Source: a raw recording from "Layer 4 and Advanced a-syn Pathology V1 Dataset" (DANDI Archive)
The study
Alpha-synuclein preformed fibrils, which seed Lewy-like aggregates, were injected into mouse primary visual cortex (V1). Neuronal calcium was then imaged there in vivo, in layer 4 at 3-6 months and, in another mouse line, at an advanced stage of pathology.

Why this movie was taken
It is one of many recordings collected to follow activity over time, not chosen for its content. It shows V1 of a live Scnn1a-Cre:GCaMP8s mouse 6 months after injection; the file does not say whether fibrils or control. GCaMP8s, mainly in layer 4 excitatory neurons, brightens when they fire; it does not label aggregates. The run is labelled DG, read as drifting gratings; stimulus times are not stored. Left: two-photon fluorescence. Right: rise above each pixel's 30th percentile in this clip, 0% (black) to +65% (white); fine speckle is noise and embossed edges are tissue motion. Raw imaging was 10 Hz; four raw frames are averaged into each of 150 frames (0.4 s apart, 0-59.6 s), an excerpt (raw frames 514-1113 of 1500). Averaging hides faster events. Frames were rigidly aligned; bleaching was not corrected. Spatial scale unknown; the view may be rotated or mirrored.

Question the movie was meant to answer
Which cells in this field, if any, change in calcium signal during the run, when, where, and are any changes shared between cells?

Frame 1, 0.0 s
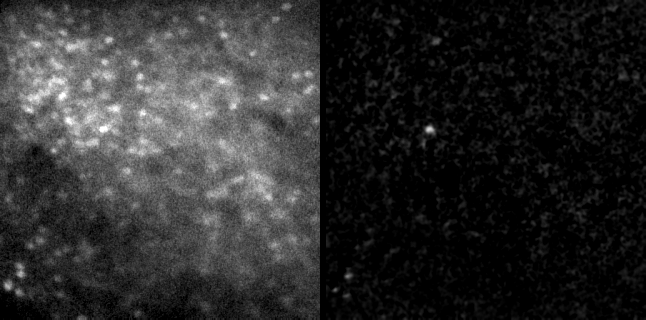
These are mostly layer 4 excitatory neurons of mouse visual cortex, the main cortical recipients of visual input relayed by the thalamus. When such a neuron fires, calcium enters through voltage-gated channels and binds GCaMP8s, which brightens within tens of milliseconds and fades over several hundred, so each 0.4 s frame blends spikes into a summed signal. Layer 4 cells in mouse V1 are often tuned to orientation or direction, so drifting gratings should recruit different subsets in turn. The study asks whether seeded alpha-synuclein pathology changes this activity; this animal's treatment is not given, and aggregates are unlabelled.

At this moment the population is mostly quiet. GCaMP-bearing cell bodies crowd one side of the field and thin out toward darker regions, where expression is probably sparser, the focal plane leaves the labelled layer, or vessels block light. Resting brightness mixes expression, depth and calcium, so it does not itself mean firing. Against its own baseline, one neuron in the dense cluster stands clearly above the rest, by nearly half of its resting signal, so it is probably firing or has just fired. A few cells in the small, separate group at the field's edge are weakly raised, as is one above the active neuron; the rest of the field shows only noise-level speckle.

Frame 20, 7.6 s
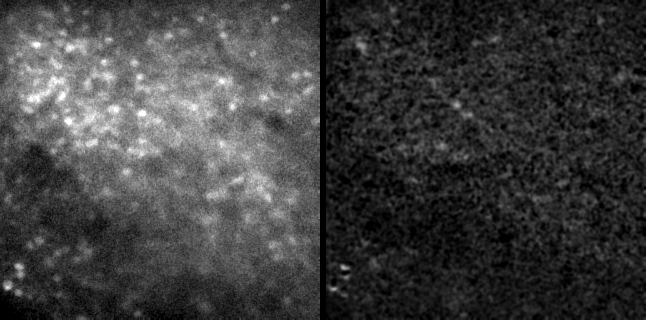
Individual neurons fire here at different times, with no sign of a shared burst. The neuron active at the start in the dense cluster declines slowly, from about 50% above its surround at 0.4 s to about 25% at 2.8-3.2 s and 10% by 5.2 s; the deeper fade at 2.4 s is part of a field-wide dip. That far outlasts a brief GCaMP8s transient, so it probably kept firing at a falling rate while pumps cleared its calcium. One cell in the small edge group rises weakly at 0.8 s and strongly from 3.2 s while its neighbours do not, then fades through 6.4 s. A cell at the far opposite margin rises around 5.2 s and falls over the next second or so. This staggering would fit differently tuned cells, but also spontaneous firing, since stimulus times are unknown.

Now two neighbouring spots of cell-body size, one at the cluster's inner border, brighten with a faint line between them. They are probably two somata rising together, although the field lifts at the same moment. The whole field flickers up and down, which could be neuropil activity or axial motion. The edge group now shows paired bright and dark rims, so its weak rise at 0.0 s may have been partly motion.

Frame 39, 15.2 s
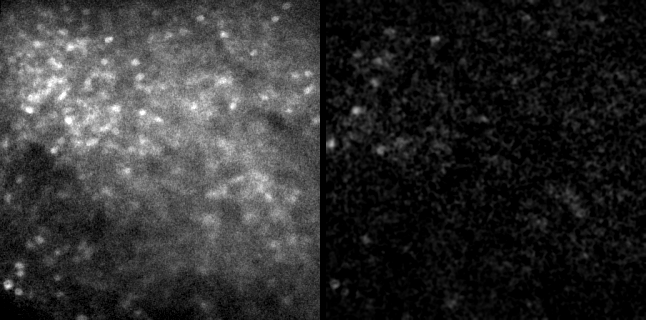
Firing continues as brief, staggered single-cell responses, with a few short overlaps. At 8.0 s several cluster somata rise together, including the pair at the inner border, and are down within about 0.8 s; the field lifts and moves slightly then, so part of this may be motion. A neuron at the sparse lower margin jumps at 8.0 s, peaks near 10.0-10.4 s and is still weakly raised at 15.2 s. That is too long for one isolated GCaMP8s transient, so it probably kept firing at a lower rate. One edge-group cell brightens for a single frame at 11.2 s, but as a crescent, beside neighbours with paired rims, so motion may explain it as well as calcium does. At 13.2 s two widely separated margin cells rise in the same frame, peak at 13.6 s and are down by 15.2 s, a fast rise and slower fall that fits paired bursts.

One neuron at the cluster's border is raised from about 12.8 s through 15.2 s, when other cluster cells join it weakly. Shared tuning or common input could recruit them, but so could a small focus shift. Diffuse brightening at 8.8 s and dimming at 10.0 s could be neuropil or motion.

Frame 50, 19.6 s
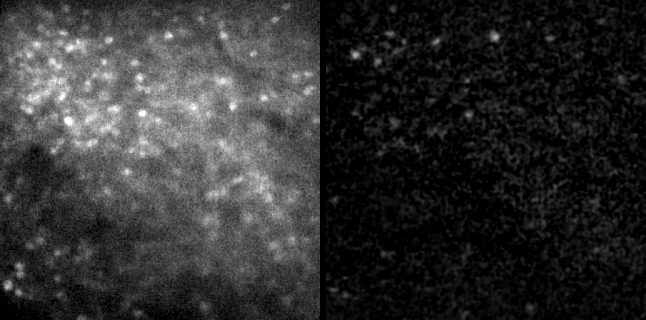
Three widely separated neurons become active within 0.8 s, after a quieter spell. Most of the dense-cluster cells raised at 15.2 s fall back by 16.0 s as the whole field dims, so that shared rise was brief and could partly reflect focus. An edge-group soma leads at 18.4 s. By 18.8 s it is already fading, while a cluster neuron jumps to about 50% above its surround and the neuron at the cluster's inner border rises by about 30%; most of their neighbours stay flat. The edge cell is down by 19.6 s, but the other two hold much of their rise, probably through continued firing. Another neuron beyond the cluster, faint at 18.8 s, climbs. Near-coincident, selective firing fits common visual drive, but chance overlap remains possible without stimulus times.

Beside the strongest responder, another cluster neuron stays modestly raised throughout, probably through repeated firing, and one on the cluster's upper side flashes at 19.2 s alone. At 16.8 s a lone cell in the sparser region rises by about 30% above its surround and decays over 0.8 s, so some of its signal is its own calcium despite the field-wide brightening. The dark upper, brighter lower field at 17.6 s looks more like motion than activity.

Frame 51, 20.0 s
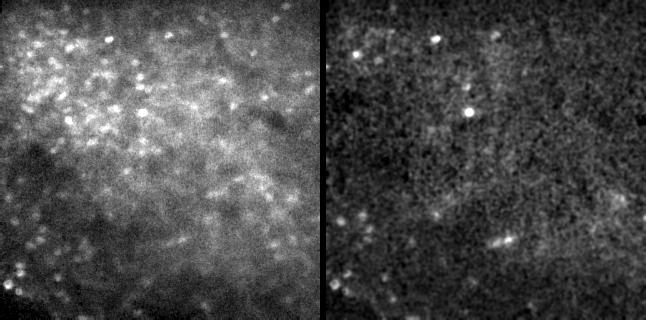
Two neurons ramp up sharply within 0.4 s, probably because each has just fired a burst of spikes. One, at the dense cluster's inner border, was only weakly raised at 19.6 s and is now the strongest responder; the other, along the cluster's upper side, was also faint. Their immediate neighbours rise far less, which favours cell-specific calcium entry. Meanwhile the neuron beyond the cluster that had been climbing is already falling, while one cluster neuron stays raised, so the active set is turning over rather than firing as one. Differently timed visual drive could do this, as could spontaneous firing.

An oblique, two-spotted streak also appears in the sparser lower field. It could be a calcium-filled dendrite, but the edge group brightens together with sharper rims and the whole background lifts, so a small focus shift may have revealed it. That shared rise is therefore weak evidence for a population response.

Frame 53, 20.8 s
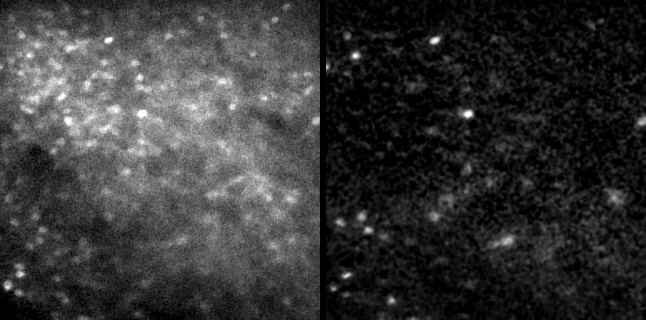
Three neurons stay strongly active while the surrounding signal falls, so their calcium rise belongs to them and not to a field-wide lift. The cells at the dense cluster's inner border and upper side remain bright from 20.0 s through 20.8 s, as does the other raised cluster neuron. Holding that level for 0.8 s suggests continued firing that keeps pace with calcium clearance, since a single brief transient should have clearly decayed. The weaker cell near the inner-border neuron fades into the background, so even close neighbours follow different time courses.

A neuron at the far margin is bright only at 20.8 s; it may have just fired, but a small sideways shift at the border could also bring it into view. The lower-field streak loses only about a quarter of its excess while the field-wide lift nearly disappears, and several other sparse lower-field cells that appeared with it also hold. This strengthens the case for real calcium in a soma or dendrite there, although the lower field stays lifted relative to the upper, as at 17.6 s, so tilt or a lasting focus change may still contribute.

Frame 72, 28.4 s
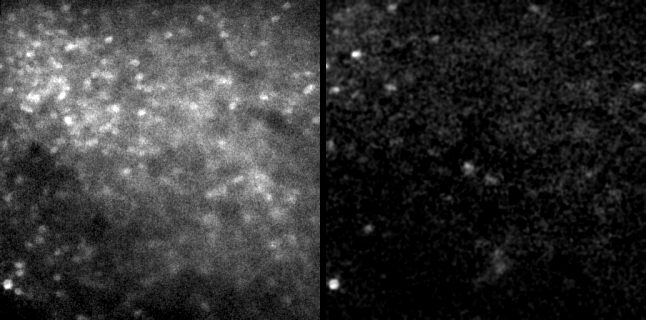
The active set turns over again: neurons that led at 20.8 s fall quiet and others take over. The inner-border and upper-side cells still fire strongly at 22.0 s, when an outer-edge cluster neuron peaks beside them at about 55% above its surround; all three decline by 23.2 s, as expected when spiking slows and calcium is cleared. A neuron just below the cluster, weak at 20.8 s, becomes the main responder at 23.2 s, nearly lapses at 26.0-26.4 s and rises again from 26.8 s, so it probably fires in two bouts.

The cluster neuron raised at 20.8 s fades, then brightens again by 27.2 s, when an edge-group soma flares far more than its neighbours and a sparse lower-field cell near the edge group joins. The first two remain bright at 28.4 s, which could reflect shared drive or coincidence.

The field-wide dip at 26.0 s and rebound by 27.2 s could be focus or neuropil, so smaller changes then are uncertain. The lower-field streak fades in place over about 4 s, through several ups and downs of the background, which fits slowly clearing calcium better than shifting focus; a separate diffuse patch appears nearby later.

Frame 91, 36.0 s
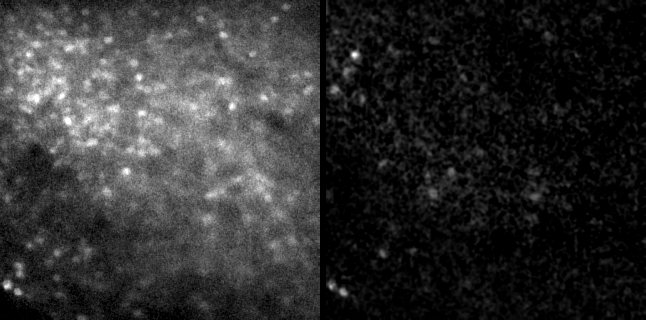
The active set turns over about once a second, with each neuron seeming to fire its own short burst. At 29.6 s a neuron at the upper margin rises sharply, as the edge-group soma from 28.4 s falls and the cluster neuron starts to fade. At 30.0 s a different edge-group soma flares, a cell on the sparser far side peaks with it, and two other cluster cells rise modestly; the upper-margin neuron is faint by 30.8 s. The flaring soma has roughly halved by 32.0 s, while most of the field is quiet.

At 33.2-34.0 s a neuron below the cluster leads, with a weaker neighbour nearby, and fades by 34.8 s. It lies several cell widths from the one that led at 23-28 s, so this is a new cell and not a repeat. At 35.6 s the cluster neuron active at 28.4 s brightens again, and the same edge soma rises beside a neighbour that outlasts it. This repeat pairing hints at shared drive, perhaps a recurring stimulus, but the edge cells rise weakly together, so motion could contribute. Field-wide lifts at 29.6-30.8 s and 33.6 s alternate with dips at 32.0 and 34.8 s. They remain ambiguous between neuropil and focus, and the dips may hide weak responses.

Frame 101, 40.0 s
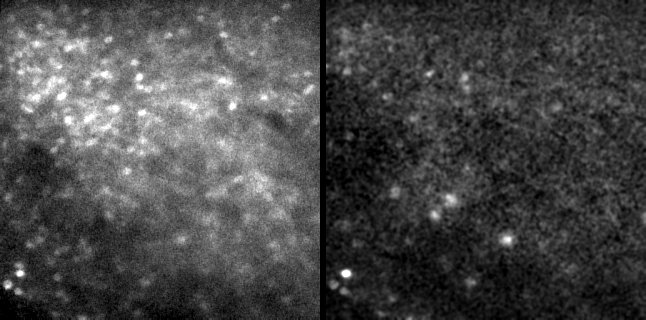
Neurons keep taking turns, and the small edge group now shows it most clearly: its cells follow separate time courses, which a shared shift cannot easily explain. One edge soma leads at 36.8 s and dims by 37.2 s. At 38.8 s it rises again beside a second soma, which had started at 38.4 s and stays bright through 40.0 s as the first fades. The second cell probably keeps spiking. This strengthens the case for real firing there, although motion may still add to their weak shared rises.

The cluster neuron from 36.0 s declines through 38.0 s, while a lower-margin cell and one at the cluster's lower border peak near 37.2 s. Another cluster neuron flares at 38.8 s, then lingers at roughly 30% above its surround through 40.0 s, as if a burst gave way to sparser spikes.

At 40.0 s a neuron in the sparse lower field appears strongly, with two weaker spots nearby. All three lie where signal also appeared at 20.0 s, the lower-field neuron at the brighter end of that earlier streak. The same cells returning suggests real, recurring activity, perhaps to a repeated stimulus, although the field lifts strongly both times and two occurrences cannot exclude a repeated focus change.

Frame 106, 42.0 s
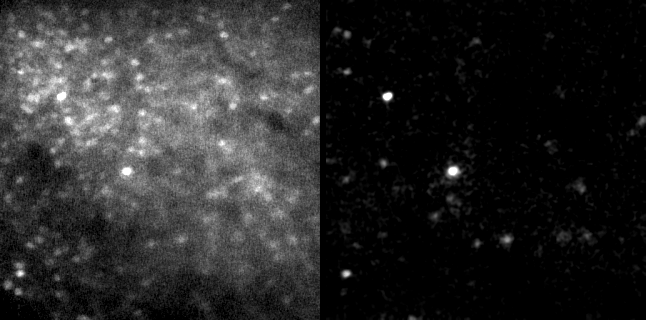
Two neurons fire strongly and hold their calcium high while the surrounding signal collapses, so their activity is clearly their own. One in the dense cluster jumps by 40.4 s and stays bright through 42.0 s, too long for a single short burst, so it probably keeps spiking. The other, below the cluster but distinct from the two neurons that led there earlier, flares at 41.6 s and is undimmed at 42.0 s. A diffuse, elongated glow appears beside it at 41.2 s, before its soma flares; this could be active neurites or neuropil, but a focus shift would look similar.

The sparse lower-field neuron remains a compact, bright soma through 41.6 s as the background changes, which favours real firing. It has lost about a third of its excess by 42.0 s, and the two spots have mostly faded. The leading edge soma declines by 41.2 s and rebounds at 41.6 s, probably a second burst. The abrupt field-wide dip at 42.0 s, possibly focus or neuropil, makes such declines hard to measure.

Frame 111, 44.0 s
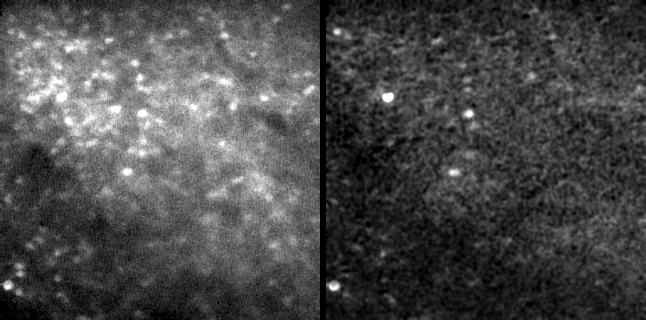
The dense-cluster neuron keeps its calcium high through 44.0 s, about 3.6 s after its jump at 40.4 s, so it is probably still spiking. It stays at or above the top of the displayed range whether the surrounding signal is low (42.4-43.2 s) or rising (43.6-44.0 s), which argues against focus as the cause, although smaller changes in its firing would be hidden. The neuron below the cluster declines gradually instead, from about 63% to 40% above its surround between 42.0 and 44.0 s. That is slower than clearance after a single burst, so its spiking probably tapers.

Meanwhile the inner-border neuron that fired at 20-22 s switches on again by 42.8 s, against a dark background, and holds about 35-45% above its surround. Its brighter appearance at 44.0 s is mostly the field-wide lift, which could be neuropil or focus.

In the edge group, the soma leading at 42.0 s fades by 42.8 s, as a neighbour appears as a faint ring and becomes a bright, one-sided crescent by 44.0 s. A ring would fit cytoplasmic GCaMP around an unlabelled nucleus, but the field is displaced slightly at 43.6-44.0 s, so motion probably adds to this cell's rise.

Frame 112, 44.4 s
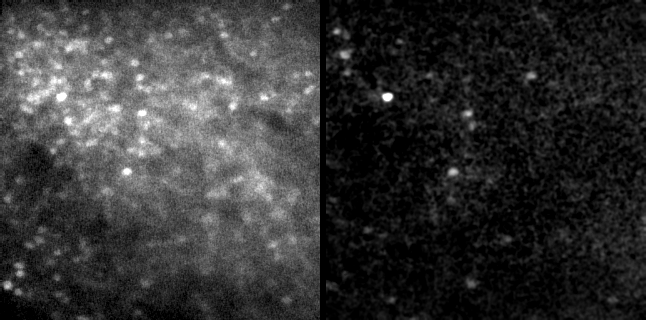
Activity splits by cell as the surrounding signal drops sharply. The dense-cluster neuron stays high, now about 4 s after its jump, so it is probably still spiking. The neuron below the cluster also stays clearly raised. The inner-side neuron looks much fainter, but relative to its surround it has lost only about a fifth, so most of that fade is the dip and its spiking has at most slowed a little.

Three other cells stand out against the falling background: one near the cluster's outer edge, one in the sparse lower field, and a mid-field neuron that was already weakly raised at 44.0 s. Fresh firing would explain somata brightening while neuropil dims, but a focus shift could sharpen some cells as it darkens the rest.

The edge-group soma collapses from bright to nearly baseline in one frame, as the field's small displacement reverses. That is quicker than calcium clearance and GCaMP8s decay would usually allow, so motion or focus probably shaped this cell's rise or its fall.

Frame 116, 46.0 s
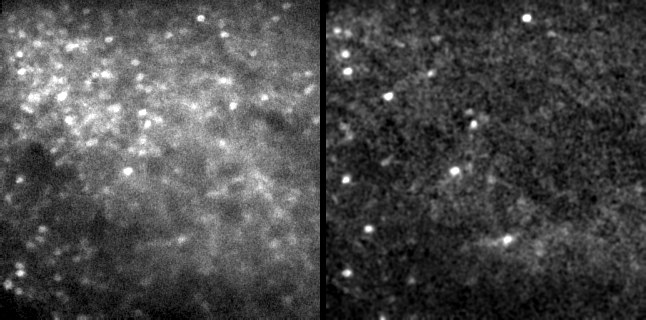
The largest active set for some time builds up over about 1.6 s, with neurons recruited in sequence rather than in one burst. By 45.6-46.0 s about 18 of roughly 100 responsive cells are raised together, more than independent timing would be expected to give, so some common influence is likely. At 44.8 s the outer-edge cluster cell strengthens and a sparse-region neuron switches on. The inner-side neuron declines slowly while its immediate neighbour takes over, peaking around 45.2 s, so the two overlap. The neuron below the cluster re-intensifies modestly by 45.2 s and holds, probably through renewed spiking. An upper-margin neuron appears at 45.6 s and is strong at 46.0 s, when a second outer-edge cell, a lone margin cell and an edge-group soma are also raised. Overlapping visual drive or a change in arousal could recruit them, but stimulus times are unknown.

In the sparse lower field, the soma active at 40-42 s brightens again from 44.8 s in the same place, now with a thin process, which favours a calcium-filled soma and neurite over focus. Diffuse signal rises around it from 45.6 s, perhaps neuropil, though motion may contribute. The long-active dense-cluster neuron remains at the top of the displayed range, now for over 5 s.

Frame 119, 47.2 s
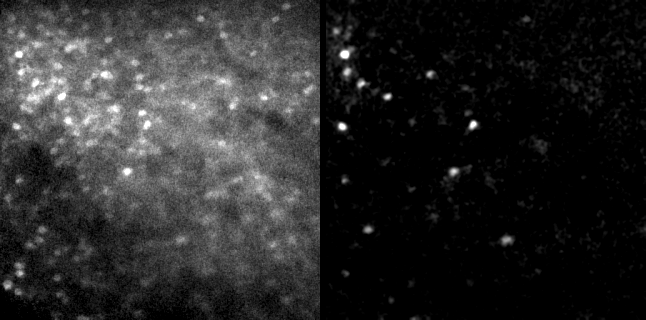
The active set narrows and shifts toward the dense cluster's outer edge, as cells recruited by 46.0 s stop firing and others join. The upper-margin neuron is already weaker at 46.4 s and faint by 46.8 s, as expected after a short burst. The lone margin cell and the edge-group soma decline more gradually, to about half of their peaks by 47.2 s, which fits calcium clearance better than an abrupt shift.

Meanwhile a neuron at the cluster's outer margin flares at 46.4 s and stays high, and another inside the cluster switches on at 46.8 s. One outer-edge cell keeps strengthening while its close neighbour weakens, so recruitment remains cell-specific, though common input is possible.

The surrounding signal drops sharply at 47.2 s, through neuropil quieting or focus. Several cells still stand out. The inner-side neighbour that took over at 44.8 s is among the brightest and probably keeps spiking, while the inner-side neuron itself has faded. The long-active dense-cluster neuron falls below the top of the displayed range for the first time since 40.4 s, but remains strong. The lower-field soma fades after 46.4 s, and its process has disappeared, but the dip exaggerates the final loss.

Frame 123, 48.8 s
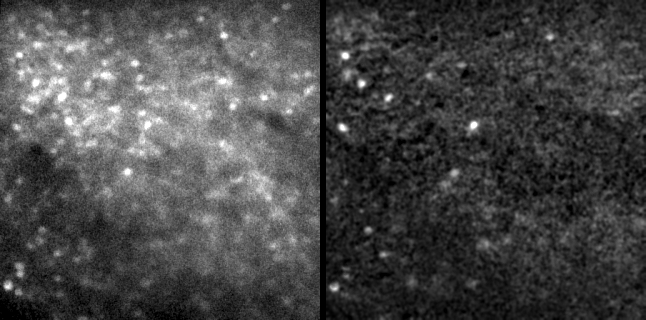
Recruitment slows, and a set of neurons already active at 47.2 s carries on. The inner-side neighbour that took over at 44.8 s stays bright in every frame, and three or four outer-edge cells persist both before and after the surrounding signal lifts at 48.4 s. Holding for 1.6 s points to continued spiking, with sustained visual drive one possible cause. The strongest outer-edge cell declines somewhat and, by 48.8 s, the neuron below the cluster fades despite the lift, so their firing has probably slowed.

New activity is sparse. An edge-group soma appears as a closed ring at 48.4 s, while its neighbours rise little and the field is not displaced. That fits calcium in cytoplasm around an unlabelled nucleus. By 48.8 s it is slightly weaker relative to its surround and looks one-sided as the field shifts a little, so its changing shape is not informative. An upper-margin neuron also rises from 48.4 s.

The lower-field soma gives way to weak paired spots, which favours some focus change there. The diffuse lift that grows by 48.8 s could be neuropil or axial motion.

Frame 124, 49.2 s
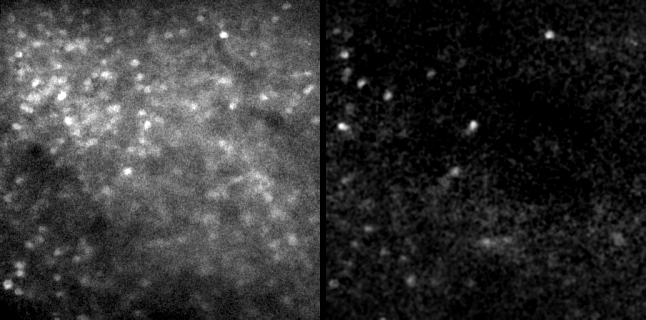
The upper-margin neuron is still firing and probably accelerating: it brightens from weak at 48.8 s to one of the strongest responders at 49.2 s, although the signal around it collapses. A general lift or neuropil spill-over cannot explain that rise. The inner-side neighbour and one outer-edge cell look dimmer but are level relative to their surround, so they probably keep spiking; another outer-edge cell declines a little more. A small cell on the cluster's upper side also stands out slightly more than before.

The edge-group soma looks faint again, but relative to its surround it steps down over about 0.8 s since 48.4 s, with half of its excess lost in the last frame. That is compatible with calcium clearance after a short burst, though small shifts of the field may add to it.

The dip is uneven: the upper field darkens while the lower field stays lifted, and an elongated streak sharpens there. Active dendrites or neuropil could produce it, but the same uneven pattern at 17.6 and 20.8 s leaves tilt or focus change possible.

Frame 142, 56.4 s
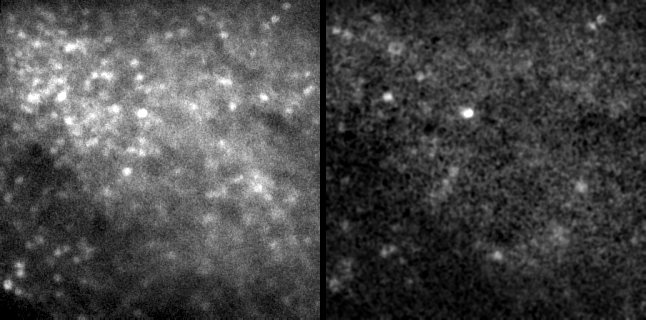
Activity passes from the outer-edge neurons to a few other cells, each on its own clock. The upper-margin neuron is much weaker by 50.4 s and nearly gone by 51.6 s, so its burst probably ended. One outer-edge cell remains strong at 50.4 s, then fades too. Two neighbouring neurons in the sparse lower field beside the edge group rise separately, one at 49.6 s and the other at 51.6 s. Both are bright at 52.0 s, still raised at 52.8 s despite the dark background, and lower by 55.2 s. That course fits spiking followed by calcium clearance better than a focus jump.

The inner-side neighbour, active since 44.8 s, finally fades between 52.8 and 55.2 s. By 56.4 s the inner-side neuron that fired at 20-22 s and 43-44 s is the strongest responder, far above the field-wide lift, so it has probably just fired another burst. A pair of upper cluster cells flashes at 54.4 s. The dense-cluster neuron that jumped at 40.4 s is still raised throughout, as if firing repeatedly.

The neuron below the cluster also stays active. An oblique process-like glow runs from its soma across bright and dark backgrounds, favouring active neurites or local neuropil over a focus shift, although the glow at 41.2 s had a different shape. Weak spots and rings at 56.4 s may partly reflect motion.

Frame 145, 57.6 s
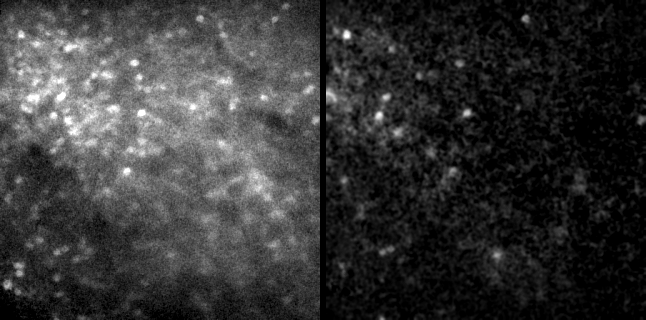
The active set passes from two cells to a new group within the dense cluster. The inner-side neuron that led at 56.4 s holds its excess through 57.2 s and has begun to decline by 57.6 s, so its spiking has probably slowed. The dense-cluster neuron raised throughout the last interval dims but remains well above its surround at 57.6 s, when a close neighbour flares and another nearby cell rises. An outer-margin neuron is already bright at 57.2 s and stronger at 57.6 s, and an upper-margin and an upper-side cell also build up. These somata brighten while the surrounding signal falls, so a field-wide lift cannot explain them; shared visual drive or coincident bursts could.

The fall is deepest away from the cluster, which keeps a slight diffuse lift. That could be local neuropil activity accompanying the new firing, but tilt or focus change remains possible. The cell at the far margin from 57.2 s is uncertain for the same reason. The compact lower-field soma stays modestly raised through the fall, probably with continued sparse firing.

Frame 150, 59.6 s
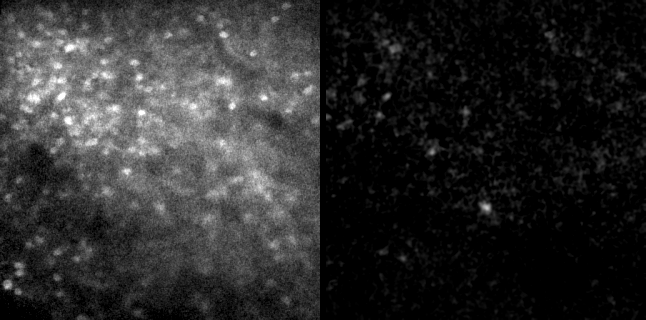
The population falls nearly silent for about a second, then one neuron in the sparser lower field switches on by itself. The surrounding signal collapses by 58.0 s, through neuropil quieting or focus, but the outer-margin, inner-side and upper-margin neurons still stand out. The upper-margin cell is nearly gone by 58.4 s, while the outer-margin and inner-side cells fade stepwise to faint by 59.2 s. That staggered decline fits spiking that stops while calcium is cleared, better than a focus jump alone. The neuron below the cluster also runs down, and the compact lower-field soma is lost by 58.8 s. One cluster neuron stays modestly raised throughout, probably through sparse firing.

The new responder is faint at 58.8 s, clearer at 59.2 s against a dark background, and strongest at 59.6 s. The final step partly shares a diffuse lift, but its earlier rise suggests building spiking. Over the whole clip, firing is mostly staggered and cell-specific, with brief overlaps; without stimulus times or treatment, neither gratings nor pathology can be assigned as the cause.

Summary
Layer 4 excitatory neurons receive thalamic visual input. Their spikes admit calcium, which GCaMP8s reports, and the signal decays as calcium is cleared. Over the minute, a small, changing set of neurons was active while most stayed near baseline. One dense-cluster neuron led at 0.0 s and declined over about 5 s. Sparse, staggered responses followed, until the inner-border and upper-side neurons dominated at 20.0-22.0 s. Three different neurons below the cluster then took turns: one at 23.2-28.4 s, a second at 33.2-34.4 s, and a third from 41.6 s onward. A dense-cluster neuron jumped at 40.4 s, stayed at the top of the displayed range until 46.8 s and never fully returned to baseline, probably through continued spiking. The largest active set built up sequentially at 44.8-46.0 s, and outer-edge and inner-side cells carried on through 48.8 s. After further turnover, most activity subsided at 58.0-59.2 s, leaving one lower-field neuron rising to 59.6 s. Activity was more widespread after about 40 s than before. Field-wide lifts and dips of about 15% recurred. They were nearly proportional across the field and left cell outlines about as sharp, which favours neuropil activity, with small focus changes still possible.

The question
The movie answers largely, but not for the cause. It clearly shows that individual neurons change, and when: the inner-border and upper-side cells at 20.0-22.0 s, the cluster neuron from 40.4 s, the neuron below it from 41.6 s, and outer-edge and inner-side cells at 46.4-48.8 s. The 42.0 s frame is strongest, because two somata stay bright against a dark background. Some sharing is real: about 18 of 100 responsive cells overlap at 45.6-46.0 s, more than independent timing gives (typically 12), though they start and stop at different times. The field-wide signal also carries a 4 s rhythm, stronger than its slower fluctuations predict and present in several comparable clips from other animals. A regular stimulus schedule would fit, but single cells were not clearly locked to it and an instrument cadence is not excluded. Brief one-sided rises in the edge group may be motion. Neither gratings nor pathology can be assigned as the cause.

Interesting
First, activity lasts very different times: about a second in many cells, but over 6 s at the top of the range in the cluster neuron from 40.4 s, which stays raised for the last 19 s. This could reflect repeated drive, or unusual excitability; a slow drift of focus may add to the long tail. I am fairly sure of the duration, unsure of the cause. Aligning all trials to stimulus times, with cell-attached recording, would test it.

Second, the pattern of active cells tends to resemble itself 20 s later. Lower-field neurons that appeared at 20.0 s returned at 40.0 s, in the same places. A clip from another animal shows a similar 20 s echo, but others do not. A repeating sequence of gratings could do this; two occurrences may be chance or repeated focus change. Confidence is low to moderate. Stimulus times, and the same test over the full run, would settle it.

Third, a process-like glow extends from the third neuron below the cluster at about 48-56 s, and a differently shaped glow preceded its flare at 41.2 s. It could be active neurites or local neuropil carrying shared input. Confidence is low to moderate. Faster volumetric imaging with a calcium-independent red marker would test it.

